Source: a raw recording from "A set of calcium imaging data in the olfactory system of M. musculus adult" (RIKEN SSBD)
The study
The authors use two-photon GCaMP imaging in living adult mice to record sensory neuron cell bodies, their axon terminals in olfactory bulb glomeruli, and mitral/tufted cell dendrites and cell bodies. The collection compares activity during nasal airflow (natural breathing, artificial sniffing or continuous flow) and during odors at several dilutions.

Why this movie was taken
It is trial 3 at airflow rate 300 (probably mL/min) in field posterior4, one of several repeats and flow rates in that field. It shows mitral/tufted cell dendrites in glomeruli; the GCaMP variant is not recorded. Both panels show the same 509 x 509 µm field. Left: fluorescence in gray. Right: dF/F against the mean of 0-9 s (black no change, red to yellow to white increase, blue to cyan decrease). There are 104 frames, 0.429 s apart, from 0.0 to 44.2 s, as a 3-frame running mean. Stimulus times are not recorded; onset near 13 s is only inferred from other sampled trials, and the offset is unknown. There is no motion or bleaching correction, and the scan is too slow to resolve sniffs, so fast flicker or banding may be aliasing.

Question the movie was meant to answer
Does calcium signal in mitral/tufted dendrites change during nasal airflow, and if so, in which glomeruli, when and in which direction?

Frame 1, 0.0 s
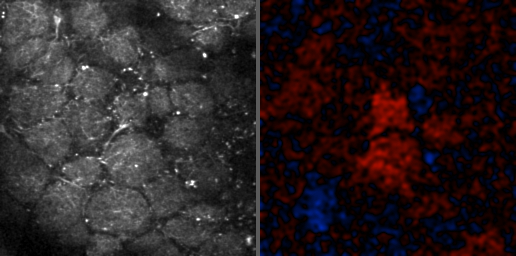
The glomerular layer of the olfactory bulb is packed here with round neuropil units, from about 45 µm across in the smallest to 130 µm in the largest. Each glomerulus holds the branched apical tufts of its own mitral and tufted cells, which carry the GCaMP signal. In the mouse, sensory axons expressing one receptor type converge on a glomerulus and release glutamate onto these tufts, while periglomerular and short-axon cells inhibit them locally and across glomeruli. The dark seams are probably shells of unlabelled periglomerular cells, and the few bright strands between glomeruli are probably dendrite trunks. Many sensory neurons also respond to mechanical pressure, to a degree set by their receptor type (reviewed in PMC13116878), so airflow alone can drive this circuit. The experiment asks which tufts gain or lose calcium when air flows.

For now the circuit is in its baseline period, and it is not uniformly quiet. Tufts in the large central glomerulus and its smaller neighbour above hold about 12-16% more calcium signal than their own 0-9 s average, while a glomerulus beside the large oval one near the bottom holds about 7% less. A faint excess of about 2% covers most of the field; repeats begin the same way, so that part is probably a recording-start effect. The larger differences follow glomerular outlines and have opposite signs, so they suggest ongoing, glomerulus-specific activity, perhaps breathing-driven. They cannot be airflow responses if flow begins near 13 s, as inferred.

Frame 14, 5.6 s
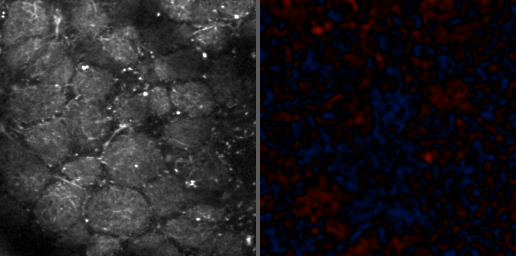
Mitral and tufted tufts keep drifting around their baselines without any apparent field-wide drive, and each glomerulus follows its own time course. The raised calcium in the central glomerulus and its upper neighbour is almost gone by 0.9 s and slightly below average by 5.6 s. A recording-start effect that fades over the same second adds to this fall, but the two stand well above it, as if a brief burst of input had ended at the start. Recovery is slower in the glomerulus beside the large oval one: it stays low until about 1.7 s, then climbs to slightly above its mean. Meanwhile the upper-left corner glomerulus dips at 1.7-2.6 s as the tufts just below it rise briefly.

Such independent timing probably reflects separate sensory inputs and local inhibition. Multi-second recovery is too slow for single breaths, although aliased breathing could mimic it, so my breathing idea remains untested. Short streaks along bright dendrites may be slight tissue movement. These small swings set the spontaneous variation that an airflow response must exceed.

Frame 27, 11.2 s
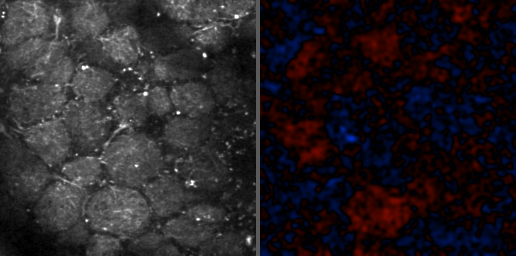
Individual glomeruli now take turns in short bouts of tuft calcium. The small round glomerulus beside the central ones brightens across its whole outline at 6.4-7.3 s, by about 15% at its peak, is back near its mean by 8.6 s, and sits slightly below it at 11.2 s. Its right-hand neighbour shares no such burst and dips at 9.4 s. This sharp boundary suggests shared input or coupled activity among one glomerulus's tufts, rather than a field-wide artifact.

The large oval glomerulus then climbs from slightly below its mean at 8.6 s to about 7% above by 10.3 s and stays high. By 11.2 s a glomerulus on the left, just above the one at the lower left edge, and two upper ones have also risen by 5-7%, while a few others dip. Local inhibition could contribute to those dips.

Repeats of the same flow in this field do not show this pattern at this time, so these bouts are probably spontaneous or breathing-related rather than triggered. A later airflow response must outlast or exceed them, or recruit more glomeruli together.

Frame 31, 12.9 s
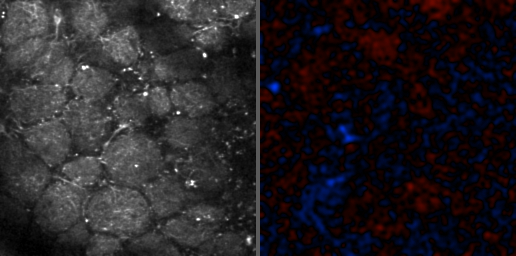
The bout of tuft calcium is ending before any shared airflow response appears. The glomerulus just above the lower-left-edge one falls back first, losing most of its excess by 12.0 s, while the large oval one holds until 11.6 s and then fades to near its mean by 12.9 s. Its bout thus lasted roughly 2-3 s, and the gradual fade probably combines falling excitation with calcium clearance and slow GCaMP decay.

The round glomerulus left of the oval dips again, most clearly from 12.0 s. The dip deepens while the oval is fading, so simple inhibition driven by the oval's peak is not well supported; withdrawn input or inhibition from elsewhere could explain it. Streaks along the nearby dendrite trunk suggest a slight tissue shift may contribute.

One upper glomerulus stays mildly raised, tufts at the top edge rise from 12.4 s, and the small round glomerulus recovers from its dip. These mixed changes still look like ongoing activity, with no clear onset yet.

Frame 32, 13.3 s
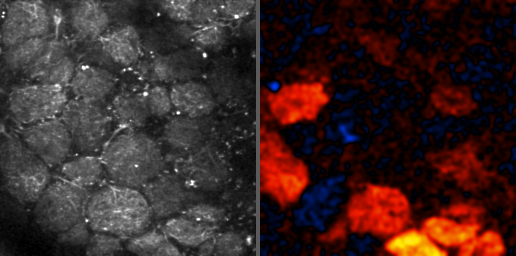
Tufts of a subset of glomeruli are now driven together, the first event that clearly exceeds the spontaneous bouts. Within one frame, calcium signal jumps by 25-30% in the left-middle glomerulus, the one at the lower left edge and the large oval, and by 40-60% in a cluster at the lower right, strongest in the bottom-edge glomerulus beside the oval. The glomerulus right of the small round one and tufts farther down the right side rise more weakly.

The same glomeruli jump at the same moment in three repeats and in trials at two lower flows, so airflow onset, rather than a chance breath or a bout, is the likely trigger. Flow probably excites mechanosensitive sensory neurons, whose glutamate depolarizes the tufts and lets calcium in; a trace odor in the air could also contribute. The running mean blurs the exact onset and rise.

Recruitment stops at glomerular borders: the large central glomerulus stays near its mean, arguing against a field-wide artifact and suggesting input strength differs among receptor types. The round glomerulus left of the oval remains low, but its dip began earlier, so airflow-evoked inhibition is not shown.

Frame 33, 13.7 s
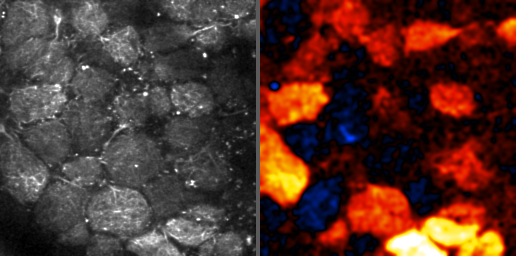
The driven population widens and most early responders strengthen, but glomeruli still differ sharply. Tuft calcium climbs further in the left-middle and lower-left-edge glomeruli and most in the lower-right cluster. The large oval gains less, from about 28% to 38%, although it began as steeply as the left-middle one. Part of every ramp is the running mean spreading an abrupt rise, and allowing for that the oval is driven hard at once and weakens sooner. Early restraint or adaptation therefore fits better than weak drive.

Tufts near the top edge, in a tapered upper-right glomerulus and at the top-right edge now join, and the glomerulus right of the small round one strengthens. This delay could mean weaker or slower input, but if the raster scans downward, an onset mid-frame would also make upper glomeruli appear one frame late.

The round glomerulus left of the oval sinks to about 7% below its mean, and the ring-like one right of the oval starts to fall. Periglomerular or short-axon inhibition is plausible, but reduced input could do the same. The glomerulus just right of the left-middle one and the one beneath it are slightly low, still within their earlier swings. The large central glomerulus remains near baseline, so recruitment is still selective.

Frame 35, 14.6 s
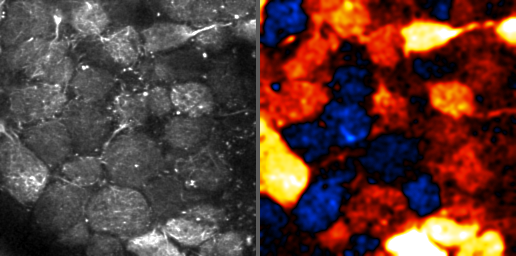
The response now splits into sustained, brief and suppressed glomeruli. Tuft calcium keeps rising in the tapered upper-right glomerulus, at the top-right edge and in the lower-left-edge group, and the bottom-edge glomerulus stays at the display limit while its right-hand neighbours pass their peak. A thin process running from the tapered glomerulus brightens too, by about half, so calcium is probably entering along a dendrite trunk, perhaps carried by spikes.

The left-middle and large oval glomeruli peak at 14.2 s, then lose about half their excess by 14.6 s while their neighbours stay high. Allowing for the running mean, their excitation was a burst of only one or two frames, under a second. Quick adaptation or feedback inhibition could end it.

Meanwhile the large central glomerulus, previously near baseline, falls about 5% below its mean across its outline, and the glomerulus right of the oval and the upper-left corner one fall about 10%. The round one left of the oval, already low, deepens to 12%. The same glomeruli fall after onset in repeats, so this is part of the response and not the earlier dip continuing. Decline after excitation begins fits interglomerular inhibition, which short-axon cells impose on output neurons of other glomeruli (PMC7304284), though withdrawn input remains possible.

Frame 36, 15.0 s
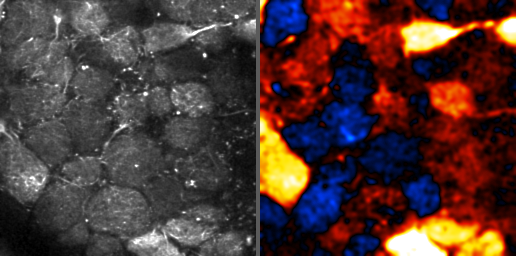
Transiently driven tufts are losing their calcium while the strongest glomeruli stay active, so the early response is narrowing to a sustained subset. The left-middle glomerulus falls from a broad, moderate rise to patchy remnants near its mean, and the oval fades further. The tufts just above the left-middle glomerulus and the two upper glomeruli near the top edge decline too, extending the brief class beyond the two seen first. A fall over about a second fits calcium clearance and GCaMP decay after input drops, with adaptation or feedback inhibition as possible causes.

The tapered, top-right-edge, lower-left-edge and bottom-edge glomeruli remain strongly raised, so the drive probably has not ended everywhere, although slow decay from larger peaks could prolong them.

The central column of suppressed glomeruli stays low as its excited neighbours fade, and the small glomerulus left of the large central one begins to dip. Suppression therefore does not simply track the left-middle glomerulus; inhibition from the sustained glomeruli or lost input could maintain it.

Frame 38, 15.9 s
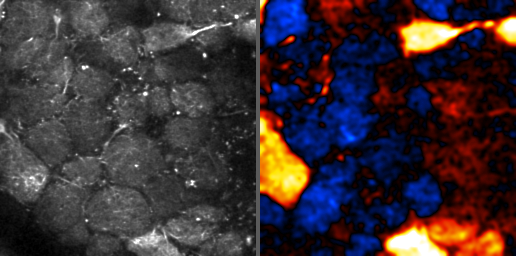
The brief responders have not just returned to baseline: several now fall below it. The left-middle glomerulus, parts of the tufts just above it and an upper glomerulus left of the tapered one go from raised at 15.0 s to slightly below their means by 15.9 s, and much of the large oval does too. Calcium clearance and GCaMP decay alone would stop near baseline. The undershoot therefore suggests less ongoing activity, perhaps from feedback or interglomerular inhibition, or weaker sensory drive. A slight focus shift or bleaching could add to such small dips.

The low region grows mainly by adding these former responders, since the large central glomerulus deepens little.

The sustained class is also uneven. Tufts in the tapered, top-right-edge and bottom-edge glomeruli stay strongly raised, but the bottom-edge one's right-hand neighbours and the glomerulus right of the small round one fade, and the lower-left-edge one slips slightly. Drive to these is probably weakening or adapting, although persistent strong signals suggest that airflow may still be on.

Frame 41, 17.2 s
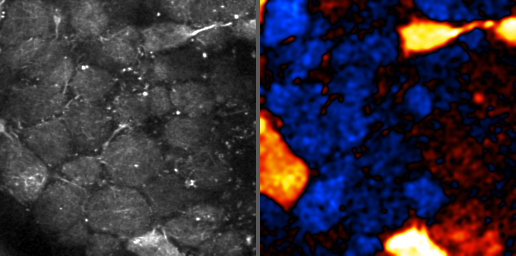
Tuft activity keeps narrowing to a few glomeruli, with a gradual decline rather than a shared switch-off. The bottom-edge, tapered and top-right-edge glomeruli still hold strongly raised calcium about 4 s after onset, although the bottom-edge signal saturates the dF/F display and could hide a small fall. The lower-left-edge glomerulus slips steadily, the bottom-edge one's right-hand neighbours fade further, and the glomerulus right of the small round one returns to near its mean. If the same reporter clears calcium similarly everywhere, these unequal declines suggest continuing drive to the sustained tufts and adaptation, inhibition or fading input in the others.

The low region also spreads: tufts below the upper-left corner glomerulus go from patchy to mostly below their means, and nearby dendrite strands lose most of their excess signal. This extension, as excitation weakens, is hard to attribute to growing inhibition alone. Lost baseline input is plausible, and slow bleaching or focus drift could add to it, but weakly raised right-side tufts argue against a purely uniform loss.

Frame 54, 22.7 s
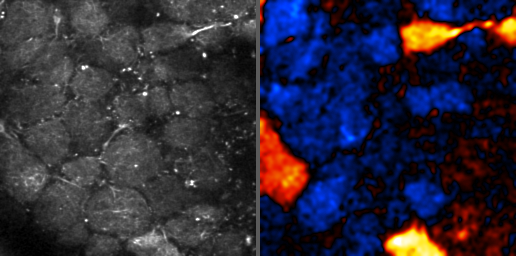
Sustained tufts remain driven but lose calcium, while weaker responders finish or reverse. More than 9 s after onset, the bottom-edge, tapered and top-right-edge glomeruli are still 70-90% above their means. At lower flows the bottom-edge tufts start as strongly, yet are back at baseline within about 5 s of onset, so the reporter can clear faster than this and input probably persists here. The strong responders each lose roughly a third of their excess, which fits adaptation better than airflow offset.

The bottom-edge glomerulus does not fade smoothly: it sags near 18.9 s, recovers by 20.2 s, sags again at 21.4-21.9 s and recovers by 22.7 s. Repeats show the same sags within about a frame, so they are tied to the stimulus. Fluctuating flow or a slow cycle of excitation and local inhibition could produce them; aliasing of breathing would have to stay in step between trials.

The glomerulus right of the small round one falls below its mean by 18.9 s and stays there, becoming another excited-then-low responder. The glomerulus right of the oval stays low throughout, while the bottom-edge one's right-hand neighbours fade to patches. Continued suppression alongside weakening excitation could reflect tonic inhibition or reduced sensory input. Low signal concentrated along one glomerulus's border near the dendrite trunk is more likely slight tissue drift than local inhibition.

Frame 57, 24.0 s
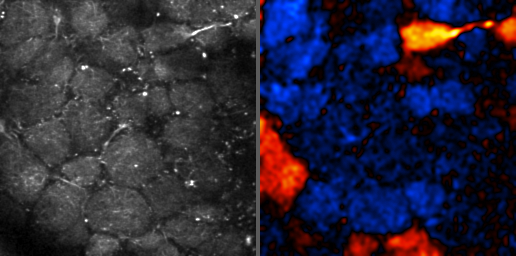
The sustained response breaks abruptly for the first time. Tuft calcium in the bottom-edge glomerulus falls from about 75% to 20% above its mean between 23.2 and 24.0 s, far faster than its earlier decline, while its right-hand neighbours and other weakly raised right-side tufts return to near their means. The top-right-edge glomerulus drops from 87% to 52% over the same interval. Bleaching or adaptation would hardly act this suddenly, and repeats break at the same moment, so airflow has probably stopped, about 10 s after it started. The tapered glomerulus falls only slightly and the lower-left-edge one hardly changes; perhaps they clear calcium more slowly or keep some drive.

As this drive falls, other tufts gain calcium: the small glomerulus beneath the oval climbs from 10% below its mean to 19% above, and the tufts just below the tapered one and, weakly, those at the lower-left bottom edge follow. The same two main rises begin within a frame or so of this moment in repeats and at lower flows, where the bottom-edge response had ended seconds before. A response to the end of flow therefore fits better than a spontaneous bout or release from inhibition by the bottom-edge tufts. In other work, neurons around glomeruli also respond to stimulus offset, probably through the glomerular network (PMC3578271). The large oval instead sinks further across its outline, so recovery is not uniform.

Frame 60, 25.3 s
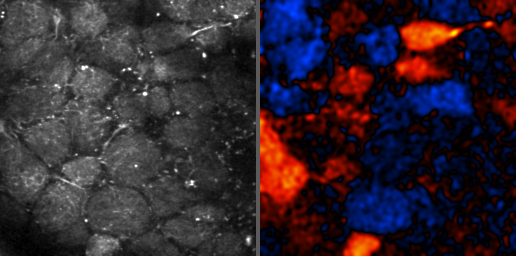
Offset now looks shared by more of the driven tufts, and a second set of glomeruli takes over. The bottom-edge glomerulus falls to near its mean by 24.9 s, the top-right-edge one drops to a weak remnant, and the tapered one dims more slowly. Calcium in the lower-left-edge glomerulus edges up, as it does in repeats, so slow clearance alone does not explain its persistence; its tufts probably still receive drive or gain new input.

From 24.9 s, tuft calcium rises above the mean in the glomerulus right of the left-middle one, in patches of the one beneath, and in the small glomerulus left of the large central one. All three had dipped during the response, which fits release from inhibition. At the lowest flow sampled, however, they barely dip and still rise at about this time, so a response to the end of flow seems the better first explanation, with release adding to it. The tufts below the tapered glomerulus and the glomerulus beneath the oval strengthen further.

Recovery is selective: glomeruli flanking the oval near their means, while the oval, the upper-left corner glomerulus and the one right of the small round glomerulus stay low.

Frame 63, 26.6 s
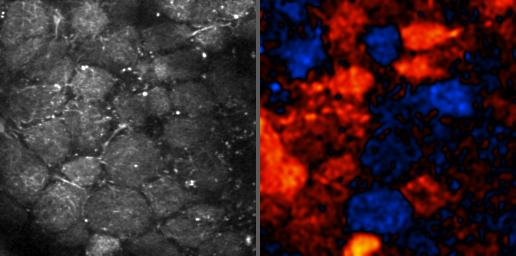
The post-airflow takeover spreads through the left side and top of the field, mostly between 25.7 and 26.2 s. Tufts in the glomerulus right of the left-middle one strengthen to about 35% above their mean, those in the one beneath fill in around their early patches, and an upper glomerulus near the top edge rises. The left-middle glomerulus passes its mean, mainly along bright strands, and the upper-left corner one climbs most of the way back. Both glomeruli flanking the oval, low throughout the response, overshoot by about 10%, the right-hand one in a ring-like pattern. These suppressed-then-raised units are consistent with release from inhibition as well as with a response to the end of flow. Repeats show the same glomeruli rising within about a second of the times seen here, which makes independently returning breathing-driven input less likely.

Dendrite strands among the left-side tufts brighten too, so a slight focus shift may contribute, but continuing selectivity argues against it as the whole cause. The oval, the glomerulus left of the tapered one and part of the one right of the small round glomerulus stay low, while the large central one remains slightly low. The tapered glomerulus and its process keep dimming, consistent with slow clearance of residual calcium.

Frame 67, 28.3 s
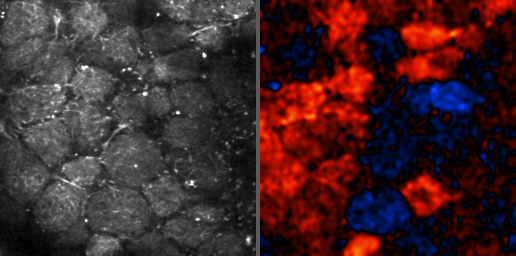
The rebound now builds in glomeruli that airflow first excited and then silenced. Tuft calcium in the left-middle glomerulus, about 10% above its mean at 26.6 s, grows through 27.5 s and fills most of its outline by 28.3 s at about 26%, completing a brief-rise, dip, then overshoot sequence. Its interior fills between strands that were already bright, so tissue shift alone is a poor explanation. The tufts just above it and the glomerulus left of the tapered one climb back toward their means, and the ring-like glomerulus right of the oval strengthens. Recovery spread over several seconds fits gradual release from inhibition or slow, glomerulus-specific rebound excitation.

Meanwhile the lower-left-edge glomerulus fades to a moderate excess and the glomerulus beneath the oval passes its peak, so their late activity was transient. The tapered glomerulus fades little now, so residual clearance alone is a weaker explanation for its persistence. The oval and the glomerulus right of the small round one remain low, and the small round one, low since shortly after onset, has only partly recovered, so suppression is not lifting everywhere.

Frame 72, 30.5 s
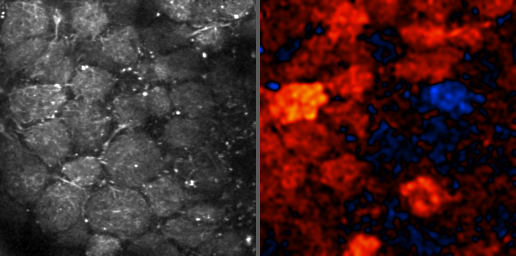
The left-middle glomerulus is now pulling away from its neighbours. Its tufts gain calcium across nearly their whole outline to more than 40% above their mean by about 30.0 s, then level off, while the glomerulus to its right and the lower-left-edge one fade. Continuing to rise about 6 s after the probable offset means active excitation rather than lost inhibition alone. Three repeats follow almost the same rise, so this is an after-effect of the airflow with its own slow clock and not a spontaneous bout. Rebound in the tufts, slow disinhibition or a lasting change in sensory input could drive it. At the lower flows, this glomerulus neither dips during flow nor shows this late rise, so the dip and overshoot are probably linked.

The last suppressed tufts recover unevenly. The large oval, clearly low at 28.3 s, breaks into patches by 29.2-29.6 s and is near its mean by 30.5 s; the large central glomerulus also approaches its mean. Their return fits waning inhibition or restored baseline input. The glomerulus right of the small round one stays low, only over a smaller area.

Elsewhere the tapered glomerulus, the tufts below it and the glomerulus beneath the oval dim, while the ring-like one stays raised.

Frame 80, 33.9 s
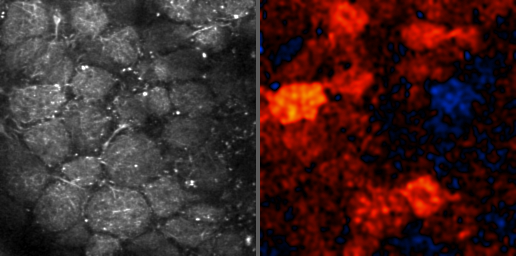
The large oval's tufts do not stop at baseline but overshoot it, completing the brief-rise, long-dip, overshoot sequence seen earlier in the left-middle glomerulus. Scattered patches appear from about 31.3 s, and by 33.9 s calcium is nearly 20% above the mean, only slightly stronger on the side facing the ring-like neighbour. An excess appearing 8-10 s after probable airflow offset is more than lost inhibition returning the tufts to baseline, and suggests renewed excitation. Repeats show the oval overshooting within about 2 s of this time, again later than the left-middle one, so the delay is a property of the glomerulus's response to airflow and not a chance bout.

Elsewhere activity shrinks to fewer glomeruli. The left-middle one holds a high plateau and the ring-like one fills slightly, while the small glomerulus above the oval fades by 31.8 s and the one beneath it more slowly. The small round glomerulus leaves its long dip with a brief burst of about 13% near 32.2 s, which repeats do not share at that size, so spontaneous activity is returning there. The tapered glomerulus stops dimming, so some drive probably persists there. The large central glomerulus reaches its mean only by about 33.5 s. The low signal right of the small round one weakens but spreads below, so suppression there is not simply ending.

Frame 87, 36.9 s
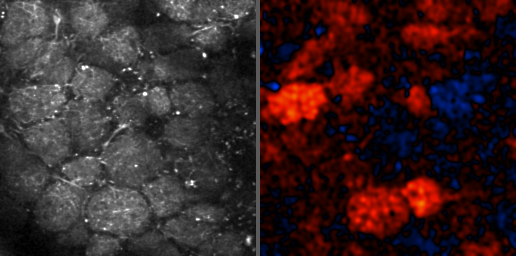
The large oval's overshoot now involves most of its tufts and holds near 20-22% above its mean from 34.7 s, as patches merge across nearly the whole outline. The ring-like one's dim centre fills over the same period. Strengthening 10 s or more after probable offset favours renewed excitation over residual calcium. The pair probably does not share one input, because the ring-like glomerulus began its rise about 5 s before the oval, here and in repeats.

Other glomeruli turn over. The left-middle glomerulus leaves its plateau and dims to about 34%, while the one beneath it and the upper one near the top edge fade. A band of tufts above the left-middle glomerulus rises slightly by 36.0 s. The small round glomerulus brightens by about 20% at 36.9 s while its right-hand neighbour stays low. That burst is absent from repeats, so it looks spontaneous or breathing-related and again shows independent control of adjacent units.

The large central glomerulus and its upper neighbour slip slightly below their means in patches, so their recovery was not stable. The tapered glomerulus loses more of its remaining excess and its process fades with it, which fits a slowly declining drive.

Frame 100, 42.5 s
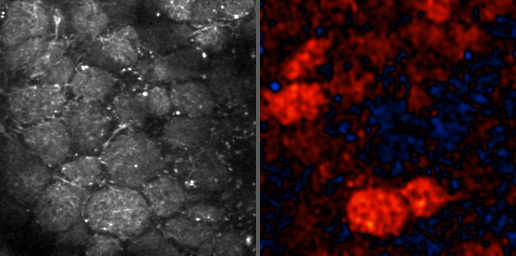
Nearly 20 s after probable airflow offset, the tufts still carry a long after-effect with individual bouts superimposed. The oval keeps climbing, from about 21% to 31% above its mean at 41.6 s, then turns down. Repeats reach similar late maxima at 39-41 s, so this very slow excitation belongs to the airflow response. Its ring-like neighbour diverges: its centre dims again by 38.6-39.5 s and recovers only partly. Separate receptor inputs, or a different balance of excitation and inhibition, could explain that.

The tapered glomerulus slips from about 18% to 10% by 38.2 s and stays there. This is the tail of a decline running since the first seconds of airflow, so slowly waning drive is more likely than a sudden switch-off.

The small round glomerulus loses its excess between 39.5 and 40.8 s, ending a bout of several seconds that repeats do not show. As the left-middle glomerulus slowly dims, the band of tufts above it strengthens from about 40.8 s.

The large central glomerulus and its upper neighbour remain slightly low, perhaps through reduced input or lingering inhibition.

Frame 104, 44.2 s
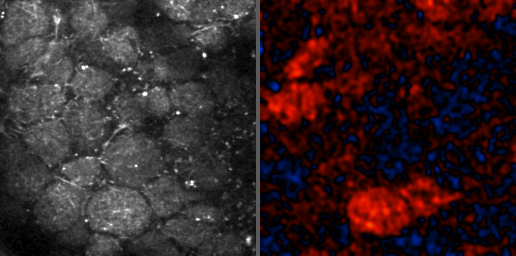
Tufts end the recording still unequal, because the airflow after-effect has not finished. The ring-like glomerulus beside the oval falls from about 25% to 14% above its mean, its centre emptying first, while the oval dims only from 27% to 22%. This further separates their drives. The left-middle glomerulus continues its slow decline to about 20%. The small round glomerulus gains an excess of about 16% near 42.9 s that mostly fades by 44.2 s, another brief bout, and its right-hand neighbour stays patchily low.

The lower-left-edge glomerulus, driven strongly during the probable airflow, ends within a few percent of its mean. Its lower part dips about 4%, no more than it did before onset, so this does not show new inhibition.

Over the trial, airflow produced sustained, brief or suppressed responses in different glomeruli, followed by glomerulus-specific overshoots. Three repeats share the final pattern closely, although they hardly share the pre-onset one, so the late overshoots are mostly tied to the stimulus. What drives them, and how far animal-paced breathing shapes the smaller bouts, is not recorded.

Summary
Each glomerulus gathers the mitral and tufted tufts that receive one sensory input type, with local inhibition shaping their calcium. From 0 to 12.9 s, single glomeruli showed independent bouts lasting a few seconds, not shared with repeats. At 13.3-13.7 s many rose together, as expected if flow excites mechanosensitive sensory neurons. Responses then split. The left-middle and large oval glomeruli burst for under a second and fell below their means by 15.9 s, while the large central and several others declined. The bottom-edge, tapered, top-right-edge and lower-left-edge glomeruli stayed raised for about 10 s. At 23.2-24.9 s the bottom-edge signal collapsed and the top-right-edge one with it, marking probable airflow offset. Several formerly low glomeruli rose above baseline from 24.0-24.9 s. The left-middle one overshot from about 26.2 s to 48% at 32 s, and the oval from about 31.3 s to 31% at 41.6 s. The tapered one declined slowly throughout. The movie ended with this after-effect unfinished and small bouts superimposed. Sensory drive and inhibition were not measured separately.

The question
Yes, for this field. Tuft calcium changes selectively and in both directions with airflow. Frames at 13.3-13.7 s show rapid increases in the left-middle, lower-left-edge, oval, tapered, top-right-edge and lower-right glomeruli. Frames at 14.6-22.7 s separate sustained increases from brief ones and show decreases in the large central glomerulus, the one right of the oval and others. Frames at 23.2-25.3 s show probable offset. Three repeats give nearly the same pattern frame by frame after onset and little shared pattern before it, and lower flows share the onset and the start of the rebound, so chance activity is not the cause. Stimulus times remain unrecorded, so exact latency is unknown. Weak decreases need caution: in repeats as well as here, small bright structures lose about a quarter of their contrast during flow, so a slight reproducible focus shift may add to them, or their own calcium may fall. Sniff-locked activity is unresolved.

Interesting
1. The left-middle and oval glomeruli both rose briefly, dipped and overshot, and the oval began its overshoot about 3-5 s later. The order holds in all four trials. At lower flows neither glomerulus dipped below baseline or overshot late. Strong flow therefore leaves a slow, glomerulus-specific after-effect. I am confident of the link to airflow but not of the cause: tuft rebound, slow disinhibition or changed sensory input. Vary flow duration and image axon terminals alongside tufts.

2. Several glomeruli dipped during excitation elsewhere, then rose after probable offset. In the one trial examined at the lowest flow, most of them barely dipped yet still rose at about the same time. An offset response, perhaps generated in the glomerular network, is therefore at least as likely as release from inhibition. Confidence is moderate. Block local GABA receptors and test whether the rise survives.

3. The bottom-edge glomerulus sagged near 18.9 s and 21.4-21.9 s and recovered each time, and repeats show the same sags within about a frame. Lower flows instead let its response end within about 5 s. Fluctuating flow or a slow excitation-inhibition cycle is possible. I am sure of the repetition, with low confidence in the cause. Record flow and respiration and scan faster.

